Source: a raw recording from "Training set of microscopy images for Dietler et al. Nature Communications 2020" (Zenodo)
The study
The authors gathered images of live budding yeast (Saccharomyces cerevisiae, W303 background) to train the YeaZ segmentation network. The collection includes normally growing, cell-cycle-arrested mutant and DNA-damaged cells, in synthetic complete medium with glucose, galactose or raffinose, in CellASIC microfluidic chips.

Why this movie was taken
It is one of many training recordings, not a designed test, and has no designated control. Its genotype, sugar, treatment and any stimulus times are unknown. There is one greyscale panel, phase contrast, 60x objective, with no fluorescent marker; bright rims around cells are phase halos. The field is the authors' crop of a larger image, about 0.108 µm per pixel (inferred), so about 28 µm across. There are 5 frames, inferred to be in time order; the interval, its evenness and the real start and end times are unknown, so rates cannot be measured. Contrast is fixed across frames, and there was no registration, so small shifts may be drift. Nobody chose the recording for an event.

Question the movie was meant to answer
No biological question is recorded. For description: what, if anything, changes in the number, size, shape, position or appearance of the cells across the five frames?

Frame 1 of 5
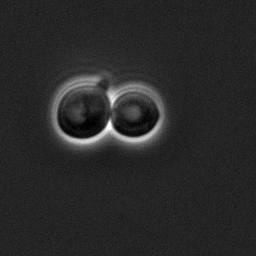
The system is a pair of budding yeast cells, each enclosed by a stiff glucan, mannoprotein and chitin wall and kept round by turgor. Yeast grows by polarity: Cdc42 marks one site on the cortex, septins form a ring there, and actin cables deliver secretory vesicles, so a bud expands while its mother enlarges little. After mitosis, a chitin-rich septum seals the neck, and the daughter's enzymes digest it.

Here, two phase-dense cells, about 5 to 6 µm across, meet at a narrow contact. They are probably a mother and daughter that have not come apart, although one still image cannot show whether their cytoplasm remains connected. The larger cell carries a dark knob, roughly 1 µm wide, on its shoulder, about a sixth of the way (near 3 µm) round its outline from that contact. It is probably a young bud, which would place this cell just past Start, but attached debris could look similar. The smaller cell has no clear bud, only a slightly pointed far end. The paler areas inside both cells are probably vacuoles, which are less dense than the surrounding cytoplasm. Both cells look dense and intact, with no sign of lysis.

No treatment is known, so the recording simply asks whether these cells grow, bud or stay unchanged. Enlargement of the knob would support a bud.

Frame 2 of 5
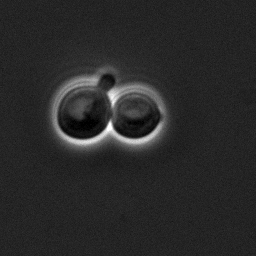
The larger cell is budding: the knob on its shoulder has grown from about 1.2 µm to about 1.7 µm wide and 1.8 µm long, and now has a rounded, phase-dense tip joined to the mother by a slightly narrower base. This enlargement at one site makes debris unlikely. The mother's outline hardly changes, as expected if actin cables are sending most new membrane and wall enzymes into the bud, with septins probably holding the neck narrow.

The smaller cell has sharpened its far end into a tiny nub, probably the start of its own bud. It lies opposite the contact, where a daughter commonly buds first in a bipolar pattern (PMC3577668); W303's usual *bud4* defect favours that pattern even in haploids. If so, the smaller cell is the daughter and is entering its cycle after its mother, though lineage remains inferred.

The pale areas changed shape in both cells, which may be vacuoles remodelling, or a small focus change.

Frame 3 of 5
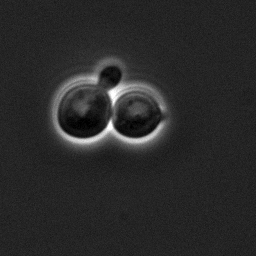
The larger cell keeps feeding its bud, which has widened from about 1.7 to nearly 2.3 µm and lengthened from 1.8 to 2.7 µm, more than doubling in volume. That mother stays close to 5.8 µm across, so its net growth is still going mainly into the bud. The dense part of the bud looks round, but counted from its pale base the whole bud is now slightly longer than wide. There is thus no sign yet of the switch from tip-directed to even wall insertion that, in other work, follows rising Clb–Cdk1 activity. The base stays about 1.5 µm wide while the bud widens, as expected of a neck fixed by a septin ring, so the two are probably still one cytoplasm.

The smaller cell's nub now projects a little further, as a faint, thin peg about 0.6 µm long that interrupts the halo. This continued outgrowth at the same pole strengthens the case for a second bud, behind the first in its cycle. The large cells remain in contact. Their pale vacuole-like areas have changed shape again, with small dark spots nearby that may be lipid droplets or other granules.

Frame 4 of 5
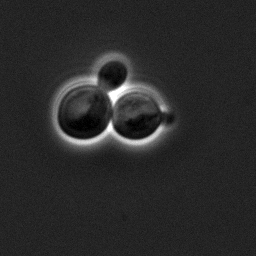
The smaller cell is now clearly budding. Its faint peg has become a phase-dense knob about 1.3 µm wide, reaching roughly 1.4 µm from the cell and joined by a paler, slightly narrower base. Growth at the same pole over three frames makes debris unlikely, so this cell has probably passed Start and set up its own Cdc42 and septin site, behind its neighbour. Its body has also enlarged slightly in each frame, by about 9% in area since the first, so it has been growing all round as well as at the bud site.

The larger cell's bud has widened from nearly 2.3 to 2.9 µm and lengthened from 2.7 to 3.4 µm, again roughly doubling in volume, while its mother's outline barely changes. In this cell, growth still favours the bud. The bud is about half its mother's diameter, which suggests S or G2 phase, but the nucleus cannot be seen. Its neck remains narrow, with no visible separation.

The smaller cell's pale, probably vacuolar region has spread irregularly toward the budding side, with dense cytoplasm running to the neck. Vacuole inheritance on Myo2 motors, which in other work begins in small buds (PMC8627559), could do this, but remodelling or focus could too.

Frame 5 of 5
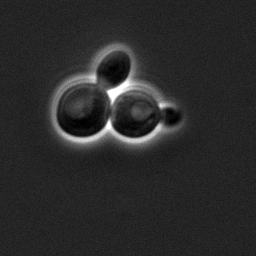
Both cells keep feeding their buds, and the larger cell's bud now grows mainly lengthwise. It has gone from about 3.4 by 2.9 µm to an oval roughly 4.4 by 3.3 µm pointing away from its neck, so vesicle delivery probably still favours the distal end. This extends the slight elongation already present two frames earlier, although a bud tilting in the chamber could also look longer. Its base is still only about 1.6 µm wide, as expected of a septin-ringed neck.

The smaller cell's bud has widened from about 1.3 to 1.9 µm and become dense and rounded, confirming a second cycle running behind the first. Both parents change little in size in this interval, and neither bud has visibly separated. The smaller parent's earlier slow enlargement has nearly stopped as its bud took over, as expected when polarity redirects wall growth, though the difference is close to measuring error.

The smaller cell's pale, probably vacuolar area has drawn into a compact, rounded body near its budding side. That fits vacuole fusion or remodelling, possibly with a focus change; no vacuole clearly enters the bud. Across the movie, two cells have each built a bud, without visible arrest or lysis.

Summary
Budding yeast grows by polarity. Cdc42 marks a cortical site, septins ring it, and actin cables carry vesicles there, so the bud enlarges inside a wall stretched by turgor while the mother changes little. None of these molecules is labelled; they are known from other work.

Time can be given only as frame number. In frame 1, two touching cells, probably mother and daughter, are present, and the larger already carries a knob about 1.2 µm wide. The knob enlarges in every later frame, to about 1.8 µm long by 1.7 wide, then 2.7 by 2.3, 3.4 by 2.9 and, in frame 5, 4.4 by 3.3 µm, on a base that stays near 1.5 µm wide. The smaller cell forms a nub at its far pole in frame 2, a thin peg in frame 3, a clear knob in frame 4 and a 1.9 µm wide bud in frame 5. The larger parent gains only 3 to 4% in area, so its growth goes mainly into its bud. The smaller parent gains about 9%, mostly before its bud is large; if round, its body added more volume than its small bud. Neither bud visibly separates, and no cell lyses.

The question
The movie answers the descriptive question clearly for outlines, and only partly for cell number and internal appearance. Two large bodies with one small knob (frame 1) become two large bodies with two obvious buds (frame 5). Bud growth is plain in frames 1 to 5 for the larger cell and in frames 2 to 5 for the smaller. The parents keep their shape and mutual contact; the larger nearly keeps its size and the smaller enlarges slightly. Whether the buds count as new cells is unresolved, because phase contrast cannot show nuclear division or cytokinesis. The pale, probably vacuolar areas change shape in every frame, but focus could contribute. Growth rates, genotype and treatment effects cannot be assessed.

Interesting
First, the smaller cell's bud in frame 4 resembles the larger cell's in frame 1, and by frame 5 it is between the larger cell's frame 2 and frame 3 sizes, a lag of two to three frames. Daughters often have a longer G1, through size control with Whi5 and daughter-specific Ace2 and Ash1 (PMC2756959), and the smaller cell's slow enlargement before budding fits that. However, in two crowded recordings filed under the same name, nearly all cells start unbudded and many have buds by frame 3. If these share one experiment, the cells may be re-entering the cycle together, for example after an arrest or medium change, and the lag may be ordinary spread. The lag is clear; the cause and lineage are guesses. Whi5 and Myo1 reporters, filmed from the previous division, would test both.

Second, the smaller cell buds opposite the contact, as a bipolar daughter usually does (PMC3577668), and W303's usual *bud4* defect favours that pattern. The larger cell buds about 60° round its outline from the contact, which is not clearly at either pole or directly adjacent, so it says little. I am moderately sure of the geometry, but two buds cannot establish a pattern. Calcofluor-stained bud scars, compared with a *BUD4*-repaired strain, would test it.

Third, the larger cell's bud becomes steadily longer than wide, most clearly in frame 5. Prolonged tip growth could cause this, as could tilting; a gap remains between the bud and the neighbouring cell, so pressing against it is unlikely. My confidence is low. Z-stacks with a Sec4 or Spa2 marker would separate these.

